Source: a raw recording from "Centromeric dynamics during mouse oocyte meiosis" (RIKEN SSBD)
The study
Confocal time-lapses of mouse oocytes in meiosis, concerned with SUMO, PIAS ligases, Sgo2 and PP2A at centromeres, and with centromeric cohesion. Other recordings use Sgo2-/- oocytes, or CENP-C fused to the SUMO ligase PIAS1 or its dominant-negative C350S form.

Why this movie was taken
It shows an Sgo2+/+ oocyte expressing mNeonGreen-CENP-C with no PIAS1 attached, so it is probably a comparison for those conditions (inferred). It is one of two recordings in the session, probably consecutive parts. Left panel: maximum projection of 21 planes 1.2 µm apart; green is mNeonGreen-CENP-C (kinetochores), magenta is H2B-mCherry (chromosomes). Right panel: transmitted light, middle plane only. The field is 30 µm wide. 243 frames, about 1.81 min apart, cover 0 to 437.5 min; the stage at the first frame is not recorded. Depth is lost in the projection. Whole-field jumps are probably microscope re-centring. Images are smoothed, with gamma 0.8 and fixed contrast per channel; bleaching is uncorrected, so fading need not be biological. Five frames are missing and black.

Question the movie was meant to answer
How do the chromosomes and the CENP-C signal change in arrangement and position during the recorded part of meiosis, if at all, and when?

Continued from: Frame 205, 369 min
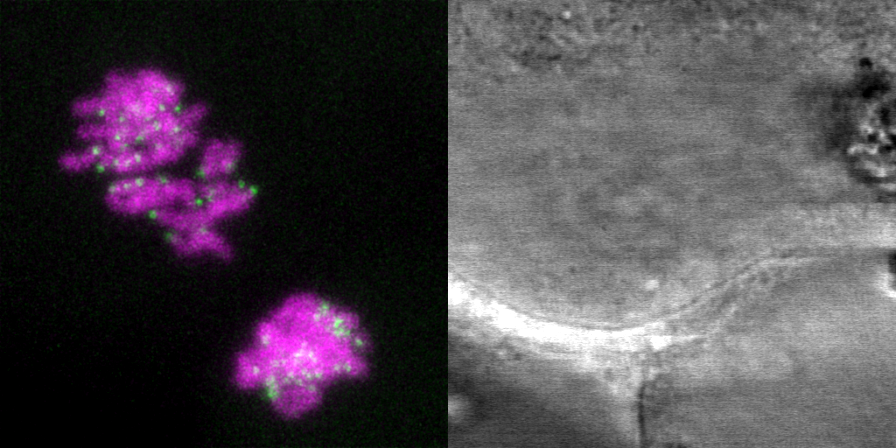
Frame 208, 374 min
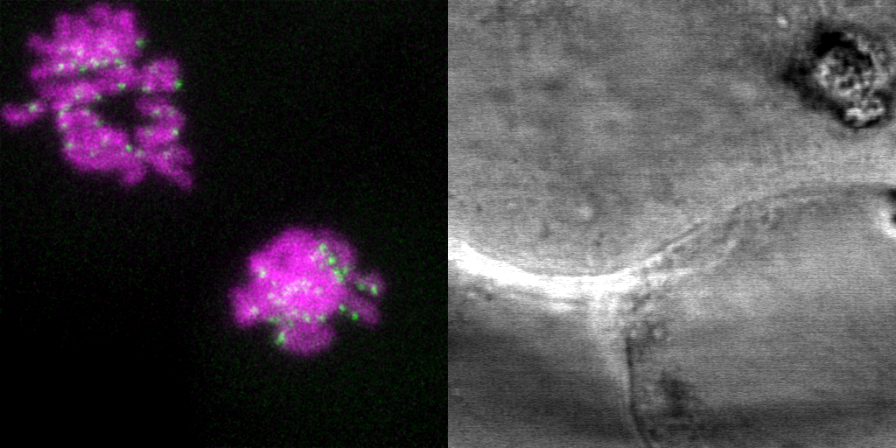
The oocyte's dyads are still being reshuffled in prometaphase II, and their set opens into a partial ring instead of flattening into a plate. By 372 min the chromatin has parted between the main cluster and the group nearer the polar body, leaving a gap about 2 µm wide that persists at 374 min. CENP-C foci lie along much of its rim, and the short dyad seen at 369 min now forms part of one side. The dyads could be lying around a spindle seen partly end-on, or uneven pulling plus tilt could have opened the gap.

One dyad juts farther from the outer flank, its CENP-C toward the set, so probably its arms extend outward. The whole set also moves steadily away from the polar-body chromatin, from about 16 to 19 µm between centres, while that chromatin largely follows the cell boundary. Spindle drift or egg rotation could explain this.

The polar-body chromatin stays clumped, but one side splays into short arms bearing CENP-C, suggesting individual condensed dyads persist there.

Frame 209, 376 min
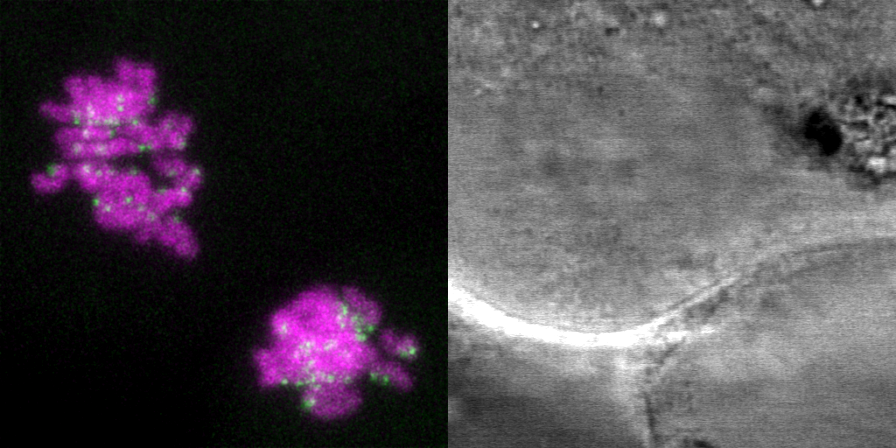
The oocyte's dyads are still jostling in prometaphase II, and the opening in their partial ring narrows from about 2 µm to a slit. Nearly all of the frame's motion is a shift of about 4 µm shared by the cell boundary and both chromosome sets. Beyond it, the main cluster and the group nearer the polar body slide past each other slightly. That closure could come from uneven kinetochore forces or a tilting ring, so I would not call it progress toward a plate. CENP-C foci still run in rows along several chromatin bands.

The flank dyad foreshortens and keeps its CENP-C toward the set, while another projects chromatin toward the polar body with a focus near its base. Both fit centromeres held inward with arms trailing outward. The two sets still draw apart slightly, to about 19 µm, so their slow separation continues rather than stopping.

In the polar body, a small CENP-C-bearing piece stands clearer of the clump, supporting persistent condensed dyads.

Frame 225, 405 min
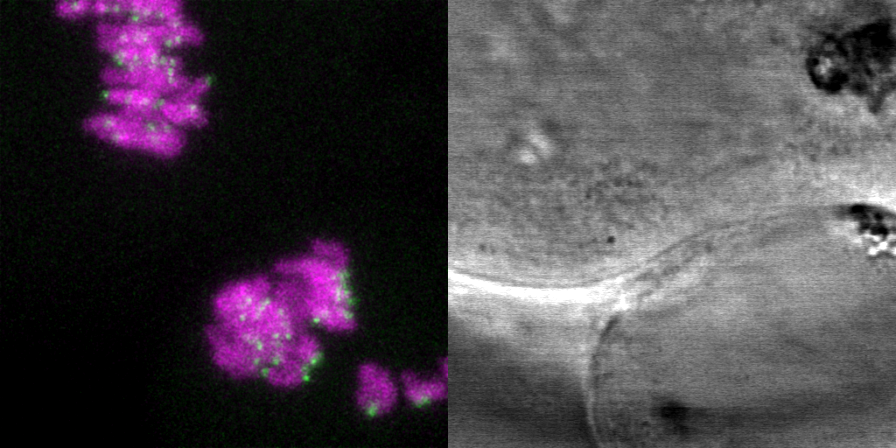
The oocyte's dyads congress into an elongated band, probably a metaphase II plate taking shape. The opening in their partial ring is gone by 390 min, and by 400 min they form a column about 12–13 µm long, most of it 6–7 µm wide. Many lie crosswise as parallel rods, as if along the spindle axis. Alignment stays dynamic: a thin strand of one or perhaps two dyads stretches several µm out from the end nearer the polar body at 390–398 min, with CENP-C near its tip at 396 min, then is largely drawn back by 400 min, probably through uneven kinetochore pulling that was rebalanced. CENP-C foci lie inside the band and along its edges, so full biorientation is unproven. The set's outer end is cut off at 405 min.

In the polar body, the clump cleaves into two lobes while individual dyads come away, two of them by 381 min. A V with CENP-C at its apex follows, fully clear of the clump by 390 min. The chromosomes there remain condensed and are dispersing, with no plate.

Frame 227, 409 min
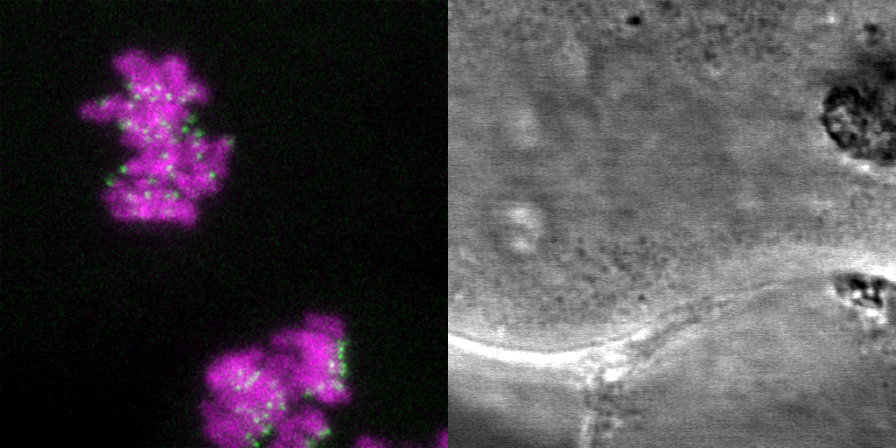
The oocyte holds its dyads in the elongated band, still short of a settled metaphase II plate. The set's outer end is now back in view, because both chromosome sets and the cell boundary shift together by about 5 µm. The whole band is about 12 µm long, so the length noted earlier holds. Many CENP-C foci lie within the band while arms project from its flanks, as expected if joined sister centromeres sit near a spindle equator. One flank dyad instead carries CENP-C at its outer tip throughout, so its biorientation is doubtful. The rods at the end nearer the polar body pack closer together, through continuing kinetochore adjustment or tilt. No sister set separates, so anaphase II has not begun.

In the polar body, a smaller lobe parts further from the clump by 407 min. CENP-C stays in rows along one face of each of two lobes, suggesting that their centromeres share an orientation, perhaps through residual microtubules or retained anaphase I polarity.

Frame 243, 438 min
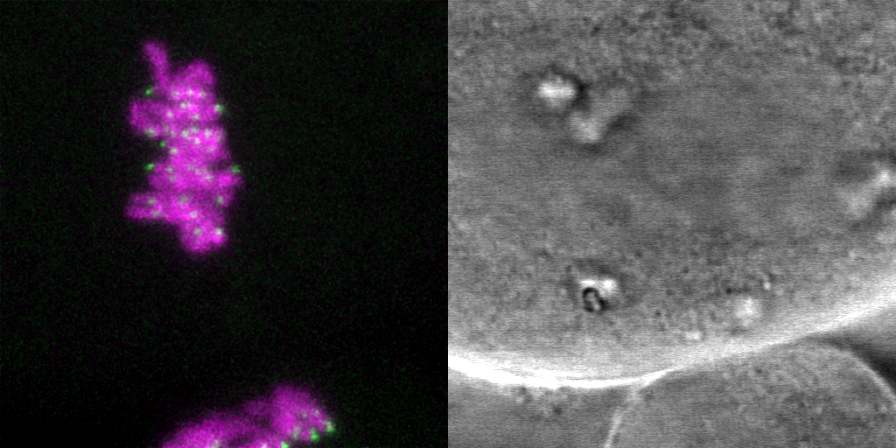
The oocyte has probably assembled a metaphase II plate seen nearly edge-on. The band thins mainly between 427 and 434 min; by 438 min its core is about 4 µm thick, down from about 5.5 µm, and its length is about 13 µm. Stronger biorientation would explain this, with a smaller contribution from tilt possible. Most CENP-C foci lie within the band and arms extend from both flanks, as expected when joined sister centromeres are held near the spindle equator. Some foci remain at the edges, and an arm still juts from the outer end, so alignment is incomplete.

The plate stands roughly at right angles to the nearby cortex, which suggests a spindle lying parallel to it, as in other metaphase II mouse eggs (PMC8448345). No sisters separate before the recording ends, which fits Emi2-mediated arrest without proving it.

The polar-body chromosomes stay condensed and partly scattered, their CENP-C row persisting along one face as most of the set leaves the field.

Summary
The oocyte divides its genome twice by releasing cohesion in steps: arm cohesion holds homologs together until anaphase I, and centromeric cohesion holds sisters until anaphase II. It begins in prometaphase I with about 20 condensed, clustered bivalents. These congress from 0 to 83 min, loosen at 94–112 min, partly through tilt, and form a metaphase I plate by 130 min. The spindle then rocks for about 100 min without parting homologs. Between 239 and 242 min homologs separate, CENP-C leading, and two sets are clear by 248 min. Paired CENP-C foci within V-shaped dyads at 259–264 min suggest that sister centromeres stay joined, as expected with Sgo2. By contrast, an Sgo2−/− oocyte of the same dataset ends with scattered rods, many carrying one CENP-C focus at an end, probably single chromatids.

One set ends up in what is probably the first polar body. From 349 min the oocyte's dyads congress again in prometaphase II: stragglers are drawn in, released and recovered by 367 min, a partial ring opens at 372–374 min, and an elongated band forms by 400 min. It thins into a probable metaphase II plate by 434–438 min. Sisters do not visibly separate.

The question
The movie answers this partly. Chromosome arrangement is clear: loose bivalents (0 min), metaphase I plate (130–237 min), homolog separation (239–253 min), scattered dyads (349–365 min) and a probable metaphase II plate (434–438 min). CENP-C stays focal at kinetochores throughout, while its geometry changes from opposite ends of bivalents, to close pairs in dyads (259–264 min), to foci mostly within the final band.

In projection the metaphase I chromosomes come from about 18 to 14 µm from the visible cortex by 224 min, with the clearest step around 80–100 min, but egg rolling could contribute. Also uncertain are sister pairing in crowded regions and cytokinesis, because the projection loses depth and the field shifts. The oocyte's own set is out of view from 257 to about 338 min. Changes in CENP-C amount cannot be judged without bleaching correction, and effects of PIAS1 need the other recordings.

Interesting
1. Faint patches in the CENP-C channel flank the bivalents from 0 to 239 min and turn with the plate. Similar patches occur in another Sgo2+/+ oocyte and in an Sgo2−/− one, so they are neither peculiar to this cell nor dependent on Sgo2. They could be CENP-C at acentriolar MTOCs, perhaps from overexpression, or autofluorescence. Their polar position is fairly secure, their identity is not. Pericentrin co-labelling, an uninjected oocyte and endogenous CENP-C staining would test this.

2. The polar-body chromosomes stay condensed to the end, begin to disperse at about 378–381 min, and keep CENP-C in rows along one face. The cell may retain M-phase activity and some centromere polarity without building a normal spindle. I am confident of the condensation, less so of the polarity. A CDK1 activity sensor, tubulin imaging and nocodazole would help.

3. The rod-shaped dyad approaches (354–356 min), retreats (358–360 min) and returns arms-first (365 min), while the V-shaped dyad joins separately by 363 min. This suggests that attachments are exchanged dyad by dyad and that arm forces may contribute. Confidence is moderate, given the projection. Three-dimensional tracking with labelled microtubules, plus dynein or chromokinesin inhibition, would separate these forces.

